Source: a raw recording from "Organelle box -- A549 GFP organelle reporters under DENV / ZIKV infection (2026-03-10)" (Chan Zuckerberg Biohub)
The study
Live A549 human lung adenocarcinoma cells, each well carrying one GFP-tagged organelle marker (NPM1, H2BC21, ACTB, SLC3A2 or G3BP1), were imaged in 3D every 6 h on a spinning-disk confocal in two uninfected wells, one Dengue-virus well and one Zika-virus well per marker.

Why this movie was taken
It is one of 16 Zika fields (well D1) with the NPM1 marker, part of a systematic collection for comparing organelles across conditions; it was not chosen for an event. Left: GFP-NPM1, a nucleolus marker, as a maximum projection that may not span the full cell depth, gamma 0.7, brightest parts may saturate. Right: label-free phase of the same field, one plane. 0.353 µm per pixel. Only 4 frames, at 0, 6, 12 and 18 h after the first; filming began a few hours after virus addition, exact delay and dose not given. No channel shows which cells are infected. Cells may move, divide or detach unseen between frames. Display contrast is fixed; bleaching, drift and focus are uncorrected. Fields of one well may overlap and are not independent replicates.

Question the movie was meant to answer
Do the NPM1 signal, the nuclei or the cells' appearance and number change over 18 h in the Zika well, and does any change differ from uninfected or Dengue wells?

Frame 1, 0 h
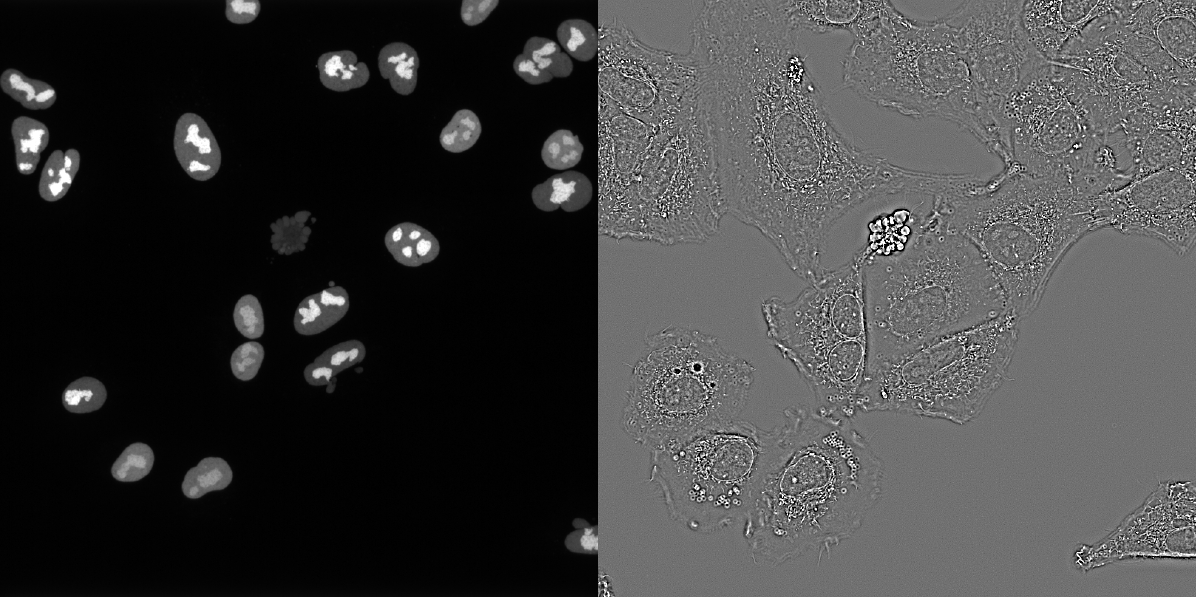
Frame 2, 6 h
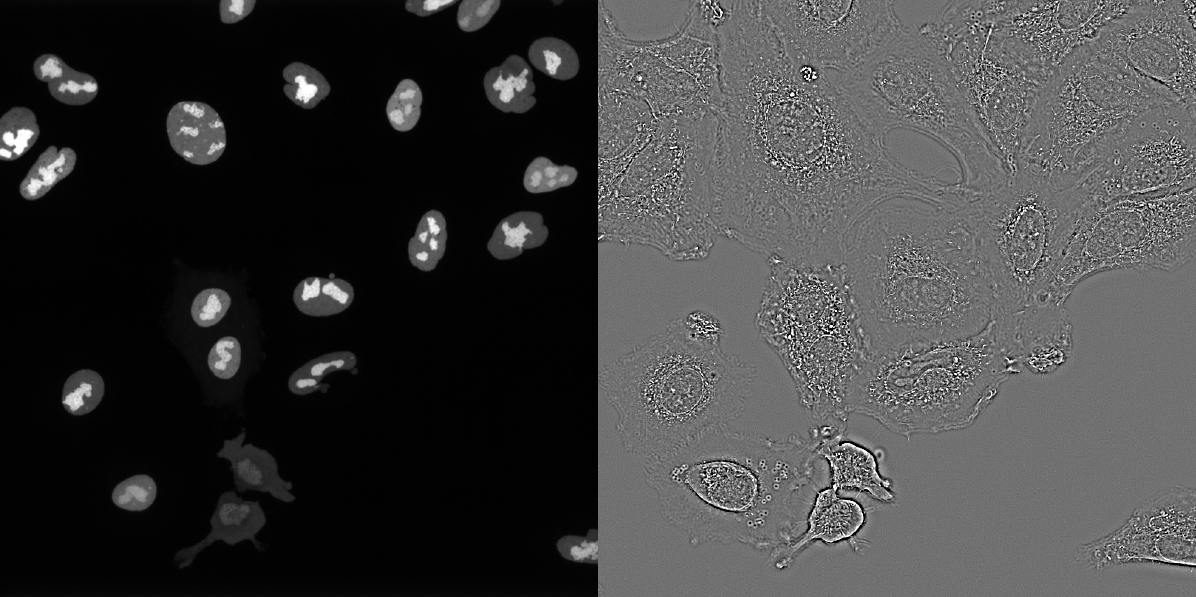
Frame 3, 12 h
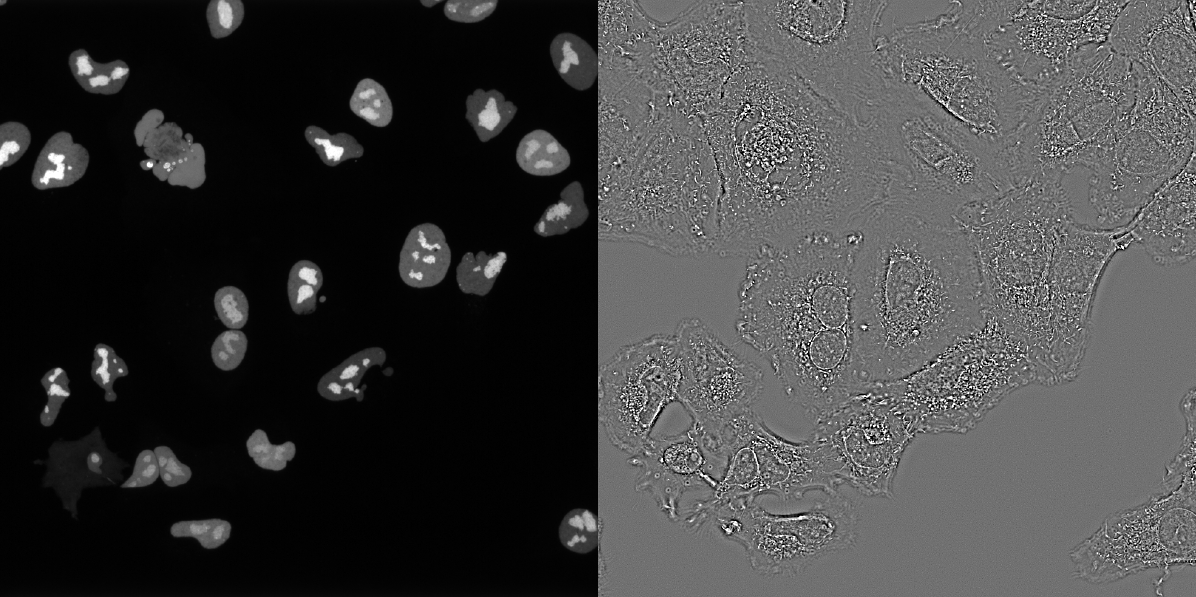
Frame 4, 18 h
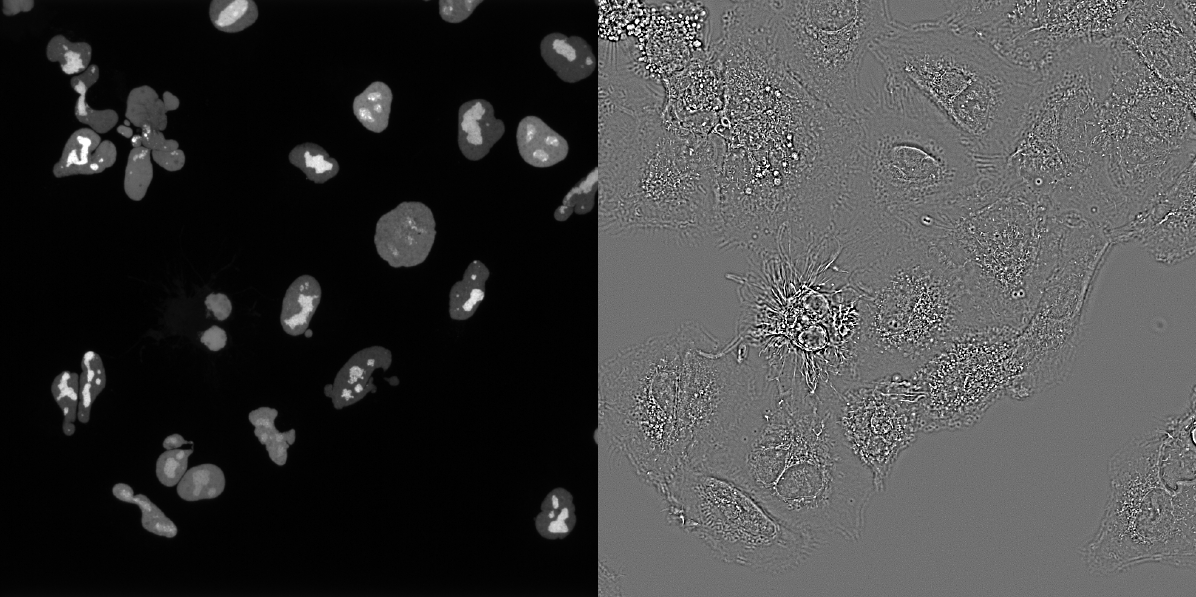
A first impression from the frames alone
A nucleus enlarges, breaks up its nucleoli, becomes multilobed and still has no normal nucleoli at least 6 h later, with NPM1 specks gathered where the lobes meet. Frames: one oval nucleus with two big nucleoli becomes large and round with scattered NPM1 patches (6 h). It is then a lobed cluster with even NPM1 and bright specks near the lobe junction (12 h), and finally a more open set of lobes with specks still gathered near the hub (18 h). Earlier measurement found total NPM1 hardly changed. Established: NPM1 re-enters nuclei after mitosis and nucleoli normally reform within a few hours around rDNA. Inference: the lobes import and keep NPM1 but cannot build nucleoli. One possible reason is that rDNA-bearing chromosomes stayed near the hub and the outer lobes lack rDNA; another is that rRNA synthesis is blocked. This separates NPM1 import from nucleolar assembly within one cell.

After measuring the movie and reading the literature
Nucleus loses its nucleoli and becomes lobed
In a Zika-exposed well, one large nucleus lost most of the bright NPM1 of its nucleoli and became a cluster of lobes; the loss had begun before the lobes appeared, and why it happened is untested.

Untested first: no frame, DNA dye, lamin, rDNA or infection marker shows whether this cell attempted mitosis, is infected or has stopped making rRNA. The cause is open.

What is seen, in one cell: a nucleus enlarges from 291 to 374 µm² by 6 h while two compact nucleoli become ragged patches, is a lobed cluster at 12 h, and an open set of lobes at 18 h. The NPM1 share in bright bodies falls 0.45, 0.25, 0.07, 0.10, and similarly at three threshold settings. Neighbours keep bright nucleoli in the same frames. The summed signal stays within 6%, but in maximum projections of a nucleus that changes shape this is not a measure of total protein. The gathering of specks at the hub is borderline (p about 0.06 in both frames), and by 18 h they lie in several lobes.

The first reader suggested that lobes import NPM1 but cannot build nucleoli, perhaps for want of rDNA. The order weakens this: in the target the fall began while the nucleus was smooth (solidity 0.98). A second bright nucleus in the field fell from 0.43 to 0.03 while growing to 392 µm², with no lobes. But that nucleus is low only in the last frame and could be entering mitosis. A Zika nucleus in another field only lost contrast and keeps faint nucleoli, and another dim lobed nucleus in the target's field also has a low share, so a link between lobing and loss is not excluded.

Size-matched controls are thin. Large nucleus-frames with a low bright share number 5 of 14 in Zika fields (three cells), 0 of 5 uninfected and 0 of 4 Dengue; among lobed or merged outlines, 5 of 37, 0 of 19 and 0 of 3. With one Zika well, no virus effect is claimed. The full sequence recurs in 0 of 5 other movies.

My leading account is dispersal before lobing (about 45%), with normal pre-mitotic breakdown, failed mitosis and slow reassembly close behind (35%). A Dengue-well nucleus that lost contrast before two nucleolated nuclei appeared shows that such loss can precede apparent division. Nuclear NPM1 without nucleoli is not special either: micronuclei in an uninfected and a Dengue field show it.

No paper accompanies the record. Nucleolar NPM1 loss in Zika-infected neural cells (PMC5709411) and multilobed nuclei in infected progenitors (PMC9093132) are published. What remains new is their order in one live A549 cell. Dense filming with DNA and lamin markers, then UBF, nascent rRNA and viral antigen, would decide.

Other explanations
1. Pre-mitotic nucleolar breakdown at 6 h, failed mitosis, then slow nucleolar reassembly with prenucleolar specks (35%). For: enlargement, ragged patches, satellite bodies, specks, one cluster without two daughters, and the Dengue nucleus. Against: no clear recovery between 12 and 18 h (0.07 to 0.10). It is close to the best explanation and not excluded.

2. rDNA stays near the hub, outer lobes lack it (10%). For: nuclear bodies without nucleoli exist here (one uninfected2_14 micronucleus in 3 frames, measured with background included; two Dengue_1 micronuclei in 2 frames). Against: the fall began before lobing, specks occupy several lobes, hub gathering is p about 0.06. No rDNA label, so not refuted.

3. Dying cell (8%). The cell stays spread and NPM1 stays nuclear, but bright vacuoles appear in phase at 18 h and the movie ends.

4. Projection, bleaching, saturation or tracking artefact producing the whole sequence (2%). Neighbours keep bright nucleoli in the same frames, and the position is continuous. Projection can create the area change, the apparent overlap of lobes and the apparent constancy of the sum, but not the loss of large bright patches unless these left the imaged depth.

For the lobing step alone, failed mitosis and deformation are not distinguished (about 60:40, inference).

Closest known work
Nearest: PMC5709411 (opened, passages). Zika infection of neural progenitors and neurons lowers nucleolar NPM1 and leaves some infected cells with none (11% of rat progenitors with MR766), attributed to ribosomal stress. Same: NPM1 lost from nucleoli without condensed chromatin there. Differs: fixed neural cells with an infection marker; no live series, A549 or lobing. Left as new: one live A549 cell in which the loss precedes lobing.

PMC9093132 (opened, passages): Zika causes multilobed nuclei, micronuclei and mitotic catastrophe in human neural progenitors. Same: multilobed nuclei. Differs: reported as less frequent and less severe in U-2 OS, Vero and HEK293; NPM1 not mentioned in the passages read.

PMC5303270 (opened, passages): Zika causes extra centriolar foci and multipolar spindles in HeLa, a possible route to failed mitosis.

PMC13517270 (opened, passages): the Zika replication compartment is a large toroidal juxtanuclear body with the centrosome in its core; relevant to the granular hub.

PMC13288479 (opened, passages): flavivirus replication vesicles cluster on one side of the nucleus, A549 included.

PMC10513380 (title and opening only): rRNA transcription maintains nucleolar structure.

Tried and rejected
Automatic lobe splitting and junction distance: the 12 h cluster did not split and maxima marked nuclear edges; replaced by an intensity-defined speck test. Tracks ZIKV10_big and un2_premit frames 3-4 switched nuclei and were not used. The first count, 5 of 158 versus 0 of 98, overstated the contrast because controls hold few large nuclei; replaced by size-matched counts. Claim that the ZIKV_2 nucleus is a full repeat: withdrawn on viewing. Claim that constant projected sum means retained protein: withdrawn. Searches for nucleoli in rDNA-free micronuclei (17, 33) and mitotic slippage (22) gave no direct match.

